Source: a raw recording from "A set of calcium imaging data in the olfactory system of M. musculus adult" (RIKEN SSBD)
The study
Two-photon GCaMP imaging in living adult mice at several stages of the olfactory system (sensory neuron cell bodies, their axon terminals in glomeruli, mitral/tufted cells), comparing activity during nasal airflow and during odors at several dilutions.

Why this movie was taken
One trial of a concentration series that also has a benzaldehyde mixture, other valeraldehyde-mixture dilutions and a blank. Here the odor is a mixture containing valeraldehyde, 1:100 (inferred from the file label; proportions unknown). The mouse is tracheotomized, with artificial sniffing, one cycle per 0.6 s (inferred). GCaMP3 (brighter when calcium rises) is in mitral/tufted cells; that these are dendrites in glomeruli is inferred. Both panels show the same 509 x 24 µm strip, 0.66 µm per pixel. Top: fluorescence in gray. Bottom: dF/F against the mean of 48-53 s: black no change, red +30%, yellow +80%, white +150% or more, blue -25%, cyan -50%. 207 frames, 0.106 s apart, each the mean of 3 scans, cover 48.0-69.8 s of a 73 s recording. Stimulus times are not recorded; onset near 55 s is inferred from other sampled trials, offset is unknown. There is no breathing trace and no motion or bleaching correction, so small or edge changes may be artifacts.

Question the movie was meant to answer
Does calcium change in the strip around odor delivery, and if so where, when and in which direction?

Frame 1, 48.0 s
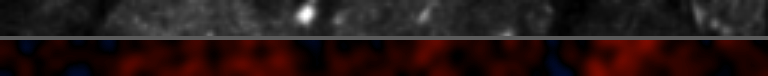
Mitral and tufted cells, the output neurons of the olfactory bulb, probably fill this strip with their apical dendritic tufts. In the bulb generally, each tuft branches inside one glomerulus, where axons of sensory neurons sharing an odorant receptor release glutamate onto it. Periglomerular and other interneurons shape that drive, and inhibition can push a tuft below its resting activity. GCaMP3 reports the resulting calcium, slowly enough to blur individual spikes. Airflow alone can also drive the tufts, because sensory neurons respond to mechanical stimulation and to background odor; here artificial sniffing would pace that input every 0.6 s. The valeraldehyde mixture will test which tufts are excited, suppressed or unaffected.

For now the system is presumably in its pre-odor state. Broad patches of textured neuropil separated by darker gaps fit several neighboring glomeruli, and the small, very bright body between two patches may be a soma or a thick dendrite with high resting fluorescence. Calcium stands modestly above the baseline average in several patches, most clearly in a dim one beyond a dark gap, while the gaps stay near or slightly below zero. A shared sniff-driven rise could explain this, but one frame cannot separate it from noise or early bleaching, and dim tissue exaggerates fractional changes.

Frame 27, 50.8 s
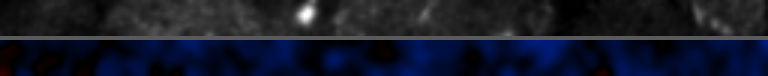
Mitral and tufted cells already follow the artificial sniff, before any sign of an odor response. Calcium across the strip rises and falls by roughly 5-10% in a regular cycle, with crests near 48.5, 49.2, 49.7 and 50.3 s and a trough after each, the latest at about 50.7 s. That spacing is the 0.6 s sniff period; averaged over whole cycles, no patch drifts by more than a few percent. In other odor-free mice, air movement locks sensory neurons and mitral/tufted cells to the sniff, partly through mechanosensation (PMC7378796), so airflow is the likely drive, with background odor possible.

Slight tissue movement paced by the airflow could add to it. But the bright body, which should dim if the tissue left focus, changes by only 1-2%, and the dim patch crests about 0.1 s after its neighbors, which a simple shared displacement would not produce. That lag explains why the dim patch could be below baseline at 50.3 s while its neighbors were above. The broad troughs are phases of the sniff cycle, not inhibition by odor.

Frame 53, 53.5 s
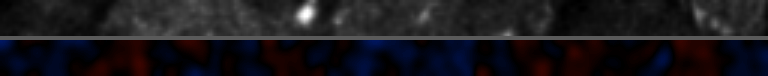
The tufts remain at rest apart from the sniff rhythm, and no glomerular patch has begun a lasting rise or fall before the inferred odor onset. Crests recur near 51.0, 51.5, 52.1, 52.7 and 53.3 s, each about 0.6 s after the last, and 53.5 s falls just after a crest as most patches return toward baseline. The rise at 52.1 s is one ordinary cycle among several. Central tufts swing by about 7% either way, while the dim patch swings by only about 3% and again crests roughly 0.1 s late.

GCaMP3 is too slow to follow single spikes, but if its signal partly decays between bursts, sniff-locked firing would leave a small ripple like this one. The bright body changes by about 1%, so loss of focus is a poor explanation for the whole swing, although a little cyclic movement may contribute. The rhythm sets the standard for detecting an odor response: that response should outlast one sniff cycle, shift the cycle average by more than a few percent, or break the shared timing.

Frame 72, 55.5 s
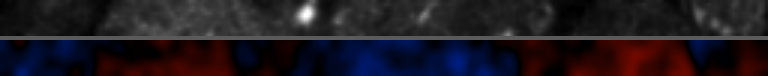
The tufts may be starting to respond differently from one another, just after the inferred odor onset. Until now they have kept to the sniff rhythm, with shared crests at 53.9, 54.5 and 55.1 s and troughs at 54.9 and 55.4 s. At 55.5 s, one frame after the trough, they split. Calcium is already up by nearly 10% in the dim patch beyond the dark gap and about 4% in the large textured patch, while central tufts and the dim outer tissue are still about 4-6% below baseline.

The order is the telling part. In earlier cycles the dim patch crested about 0.1 s after its neighbors, which is why it could be low when they rose at 53.8 s; now it rises ahead of them. New receptor input reaching some glomeruli on this sniff would produce that reversal. Its low resting fluorescence still inflates the fractional change, and one frame is brief evidence.

The low central tufts are no deeper than in an ordinary trough, so inhibition is unproven. The 0.6 s swings themselves are probably airflow-driven calcium rather than breathing movement.

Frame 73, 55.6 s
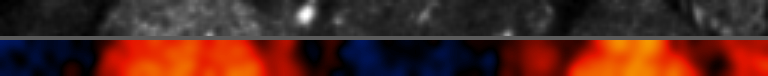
Mitral and tufted cell dendrites in two separate glomeruli now show a strong calcium rise, the first clear candidate for an odor response. Within about 0.1 s, the large textured patch and the dim patch beyond the dark gap climb from a slight elevation to roughly 40-60% above baseline, well beyond the earlier swings. The raw signal brightens too while the texture and the bright body stay in place, so movement or low resting fluorescence alone is an unlikely cause.

The rise fills each patch nearly to its border, as expected if all its tufts share input from one receptor type. Glutamate from sensory axons probably depolarizes them together, admitting calcium through NMDA receptors and voltage-gated channels; gap junctions and glutamate spillover can synchronize such tufts.

The tissue at the far edge rises less. Tufts in the central patches stay slightly below baseline, no lower than before, so they are not recruited, but inhibition remains unproven. The split at 55.5 s was probably this rise beginning.

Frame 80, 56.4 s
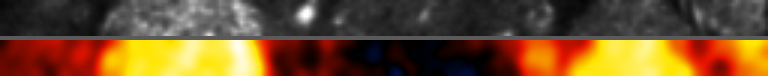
Tufts in the two responding glomeruli now hold a strong calcium rise that outlasts a sniff cycle. It is fast until about 55.8 s, then levels off near 80-95% in the dim glomerulus, while the large one climbs to about 100-140%, highest toward the bright body. The dim glomerulus sags slightly near 56.0 s and recovers by 56.3 s, so each sniff probably renews its drive before GCaMP3 decays. Recruitment is graded: the far-edge neuropil reaches roughly 50-65% and a ring-like profile beside the dim glomerulus about 50%. The ring, some 20 µm across with a dim center, may be a tufted cell soma whose nucleus excludes GCaMP3.

A blank trial of this series rises at the same moment in the same places, but only to about 30-50%. Part of this response may therefore reflect airflow or residual odor; the excess is the better sign of the odor.

Central tufts sink to about 8% below baseline near 56.0 s and average about 5% below it over the first sniff, lower than any pre-odor cycle. In the blank they rise instead. Brief odor-evoked suppression is therefore likely, by inhibition or by reduced sensory drive, though slight displacement could contribute.

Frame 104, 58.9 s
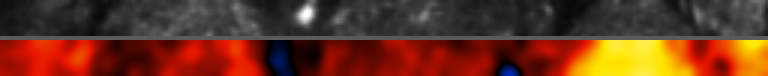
Mitral and tufted cell dendrites in the two strongly responding glomeruli now part ways: the dim one keeps pulsing near 70-100%, while the large one loses its rise. After a plateau to about 56.8 s, the large glomerulus falls to about 10-30% by 58.9 s, first on the side away from the bright body. The ring-like profile fades almost in parallel, so it follows the large glomerulus rather than its neighbor. Adapting sensory input or inhibition could curtail the drive.

Other tufts are newly recruited. The dim outer tissue pulses with each sniff and averages about 28%, far above its level in the blank trial. Central tufts recover from their early dip and reach crests of about 25% by 58.8 s.

Sniff timing splits as well. The large glomerulus now crests about 0.2 s before central tufts, having lagged them slightly before the odor; the blank shows no such shift. Shared movement would not do this, whereas mitral cells are known to advance their phase during excitation (PMC7378796).

A narrow zone beside the large glomerulus slips below baseline after its initial rise, possibly through local inhibition. A small spot at the strip's edge also darkens, where slight displacement is a simpler cause.

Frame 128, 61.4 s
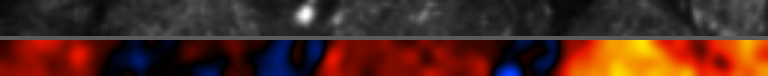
Mitral and tufted cell dendrites in the large glomerulus finish losing their calcium rise, while other tufts are driven harder by each sniff. The large glomerulus averages about 12% at 60 s and reaches baseline near 61 s, fading last on its side toward the bright body; its remaining ripple is small and still about 0.2 s ahead of central tufts. The ring-like profile is also back near baseline. The dim glomerulus pulses between about 60 and 95%, its cycle average easing slightly, and far-edge tufts decline toward 50%.

Central tufts gain strength: their sniff pulses now run from about 10-15% to 35-38%, and the average climbs to about 25%. The dim outer tissue pulses to about 44%. In the blank trial the same central tufts stay near 10% without building up, so this looks like delayed odor recruitment after the early dip. Facilitating and adapting drives occur side by side in glutamate input to other glomeruli (PMC8059884), so sensory input could explain both trends.

The narrow zone beside the large glomerulus averages about 5% below baseline, where the blank is raised by about 20%. Mild local suppression is plausible, though the bright body has begun to creep toward it by under 1 µm.

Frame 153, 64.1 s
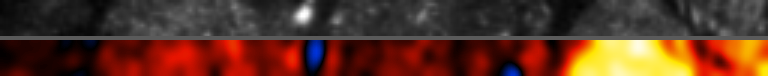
Mitral and tufted cells now lose part of their drive abruptly, probably because the stimulus ends. Central tufts fall from about 30% at 61.7 s to near baseline by 62.1 s, the dim outer tissue falls with them, and the dim glomerulus sags to about 50%. Tufts also fall at about this time in a blank trial of the series, as expected for a shared switch-off of odor or air. The steep loss supports the view that the central rise was stimulus-driven rather than drift. The dip at 63.2 s is only a sniff-cycle trough.

The dim glomerulus then rebounds to crests near 100-105%, with a cycle average of about 87-89%, much as early in the response. Because it recovers after the probable offset, its tufts may now carry an after-response, from lingering odorant, persistent receptor activity or released inhibition. The large glomerulus, silent at the end of stimulation, begins a weak rise, averaging about 13% at 64.1 s, and the zone between it and the bright body also recovers. Relief from adaptation or inhibition would fit.

A different low zone appears on the far side of the bright body. That body has shifted by about 1.3 µm toward the large glomerulus, so displacement explains this zone.

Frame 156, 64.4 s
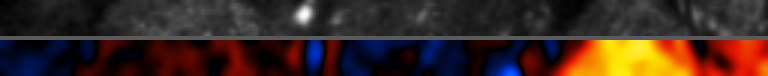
Mitral and tufted cell dendrites lose signal together over 0.3 s as the strip passes from crest to trough of one sniff cycle, so this is not a further step down in the response. The large glomerulus falls from about 15-30% to 0-15% above baseline, central tufts and the dim outer tissue slip from slightly raised to slightly below it, and the dim glomerulus drops from its crest to about 65-85%. The far-edge tufts fall from nearly 60% to about 35%.

Active and inactive tissue lose a broadly similar fraction of total brightness, on the order of a tenth or more. Slight cyclic movement could do that, but so could a shared airflow-driven calcium rhythm, and the bright body changes by only about 1%, which argues against a large shift in depth. The timing has also changed since the stimulus: the large glomerulus, which then led central tufts by about 0.2 s, now crests almost with them.

Beneath the rhythm, the cycle-averaged activity of the dim glomerulus is unchanged near 89%, and the large glomerulus keeps a weak rise. The shallow central dip is a sniff trough and no evidence of suppression.

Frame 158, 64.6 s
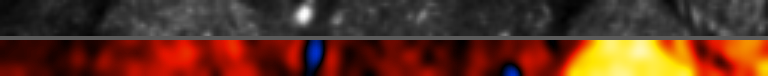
Mitral and tufted cell dendrites regain within 0.2 s the signal they had just lost, as the next sniff-cycle upstroke begins. The dim glomerulus recovers to roughly 85-120% above baseline, the large one climbs to about 15-40%, and the far-edge tufts rise to about 50%. Crests at 64.1 and about 64.7 s are one 0.6 s cycle apart.

The tufts do not all turn together. At 64.5 s the large and dim glomeruli and the far-edge tufts are already rising while central tufts are still slightly below baseline; central tufts reach about 10-15% only at 64.6 s. A fresh sniff could drive the large glomerulus and far-edge tufts a few hundredths of a second ahead. Before the odor the large glomerulus lagged central tufts slightly, so this small lead may be a remnant of the larger shift during stimulation. It is short compared with the frame interval, and only its repetition over cycles would make it secure.

The weak rise in the large glomerulus is more than a shared swing, because its average over the whole sniff cycle is also raised. The zone on the far side of the bright body stays low, as expected from displacement.

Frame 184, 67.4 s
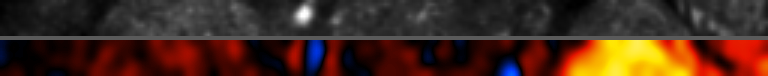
Mitral and tufted cell dendrites in the dim glomerulus stay strongly active, averaging about 85-88% above baseline some 5 s after the probable end of stimulation near 62 s. This is probably an after-response: odorant may linger, or its receptor activity may be slow to end. Prolonged glutamate input after odor offset has been seen in some other glomeruli (PMC8059884). The far-edge tufts also stay raised, at an average near 43-45%.

Over this, the strip keeps the sniff rhythm, with crests at about 64.7, 65.3, 65.9, 66.5 and 67.1 s; 65.0 and 67.4 s lie near troughs. Frames chosen at crests or troughs should therefore not be read as rises or falls in the response.

The large glomerulus averages about 20-24%, roughly twice central tufts, reversing their order at 60-61 s. Its sniff-locked ripple is also larger than before the odor. A renewed weak drive after adaptation or inhibition has eased would fit, although slow drift could contribute a little. The ring-like profile rises with it to about 20%, again sharing its time course. The small edge spot deepens in troughs and shrinks at crests, so its low level owes more to displacement and the shared rhythm than to local inhibition.

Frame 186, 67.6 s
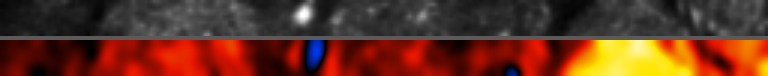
Mitral and tufted cell dendrites across the strip swing up again within 0.2 s on the next sniff, and the large glomerulus leads slightly. Its calcium is already climbing at 67.5 s, while central tufts are at their trough and the dim outer tissue is near baseline. By 67.6 s all have risen: the large glomerulus to about 25-40%, central tufts to about 10-30%, the far-edge tufts to about 50%, and the dim glomerulus to roughly 80-130%.

The large glomerulus also led central tufts at 64.5 s, five 0.6 s cycles earlier. Averaged over the cycles so far since stimulation probably ended, the lead is only about 0.04 s, but before the odor the large glomerulus lagged by about 0.05 s. This favors weak sniff-paced receptor input that reaches its tufts a little earlier than before, with airflow probably driving the common rhythm. Cyclic movement could add to every upstroke, yet it would not by itself explain why the order reversed.

The edge spot shrinks as the strip rises, while the zone on the far side of the bright body persists, so neither shows odor-driven suppression.

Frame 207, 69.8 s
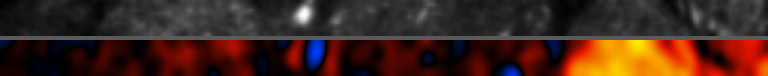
Mitral and tufted cell dendrites in the dim glomerulus remain strongly active to the end of the record, almost 8 s after stimulation probably ended. Their sniff crests reach about 80-125% above baseline at 68.3 s, and the last frame, near 60-80%, falls at a trough of the shared rhythm. Averaged over whole cycles, the response eases from about 88% to 75% in the last two seconds, so the after-response may be starting to decline. The far-edge tufts stay raised at about 40%.

The large glomerulus keeps a weak rise averaging about 20%, and the ring-like profile has a similar level. At 68.7 s the large glomerulus is already recovering while central tufts are still low, and at 69.1 s it falls slightly before they do. That is the same small lead seen on earlier cycles, not a loss of its drive.

Central tufts also end modestly above baseline, averaging about 15% over a cycle with crests near 25%; only the final trough brings them close to zero. Slow drift may contribute, since the tissue has moved by about 2 µm. No tufts here show a convincing decrease. Excitation clearly differs among glomeruli, brief and then weakly renewed in one and sustained in another.

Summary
Mitral and tufted cells carry odor information out of the olfactory bulb. In general, each apical tuft samples one glomerulus, where sensory axons sharing a receptor excite it and interneurons shape that drive. From 48.0 s the tufts already follow the 0.6 s artificial sniff, swinging by roughly 5-10%, probably driven by airflow. From 55.5 s tufts in two glomeruli rise together, reaching about 40-45% at 55.6 s. By 56.4 s the large glomerulus stands near 100-140% and the dim one near 80-95%, with weaker rises in far-edge neuropil and a ring-like profile.

They then diverge. The large glomerulus declines after about 56.8 s and reaches baseline near 61 s, while the dim one keeps pulsing with each sniff. The dim outer tissue is recruited to about 30%, and central tufts dip briefly, then build up to about 25%. Both lose this abruptly at 61.7-62.1 s, probably at stimulus end. Afterwards the dim glomerulus rebounds and stays high to 69.8 s, while the large one recovers weakly to about 20%.

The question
Yes, calcium changes, mostly upward, from 55.5 s until about 62 s, with after-responses beyond. The 56.4 s frame shows both glomeruli active; 61.4 s shows the large one silent while central and outer tufts are driven; 69.8 s shows the dim one persisting. A blank trial of the same series, identified only by its label, also rises at 55-56 s and falls near 61-62 s. Its rises peak near 40-45% averaged over a sniff, against about 105% in the large, 90% in the dim and 75% in the far-edge tissue here, and none persists after 62 s. So airflow or residual odor may explain part of the response, but not its size, its divergence or its aftermath.

Decreases are small. Central tufts average about 5% below baseline over the first sniff, whereas they rise in the blank; the two weaker valeraldehyde dilutions also show the dip, about 10% deep and sustained at 1:900. A zone beside the large glomerulus falls about 5% below baseline from 59 to 61.5 s. Suppression is therefore likely in the central tufts and possible in that zone. The persistent low zone on the far side of the bright body reflects a drift of about 2 µm. The benzaldehyde mixture at 1:100 gives a similar early pattern, so the response map alone does not identify the odor. With one trial per condition and unrecorded stimulus times, this remains provisional.

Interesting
1. The large glomerulus responds more briefly to stronger odor. Its cycle-averaged response falls to half its peak at about 58.2 s in both the 1:100 and 1:300 trials and at 59.3 s in the 1:900 trial; at 59 s about 20, 33 and 62% remain. Adaptation and facilitation already appear in glutamate input to other glomeruli (PMC8059884), so sensory adaptation or presynaptic inhibition is a good candidate. Imaging sensory axon terminals here, with and without GABA-B blockade, would test it. I am confident of the divergence, not its cause.

2. During stimulation the large glomerulus crests about 0.2 s before central tufts, having lagged by 0.05 s before. The blank shows no such advance, and the lead shrinks to about 0.14 s at 1:300 and 0.02 s at 1:900. An odor-evoked phase shift is more likely than movement, since the bright body barely changes. A breathing trace and a calcium-insensitive reference would settle it. Confidence is moderate.

3. The ring-like profile, perhaps a soma, follows the large glomerulus some 180 µm away rather than its dim neighbor, in rise, decay and late recovery. It may belong to a glomerulus with similar drive. Confidence is low to moderate; tracing its dendrite would help.

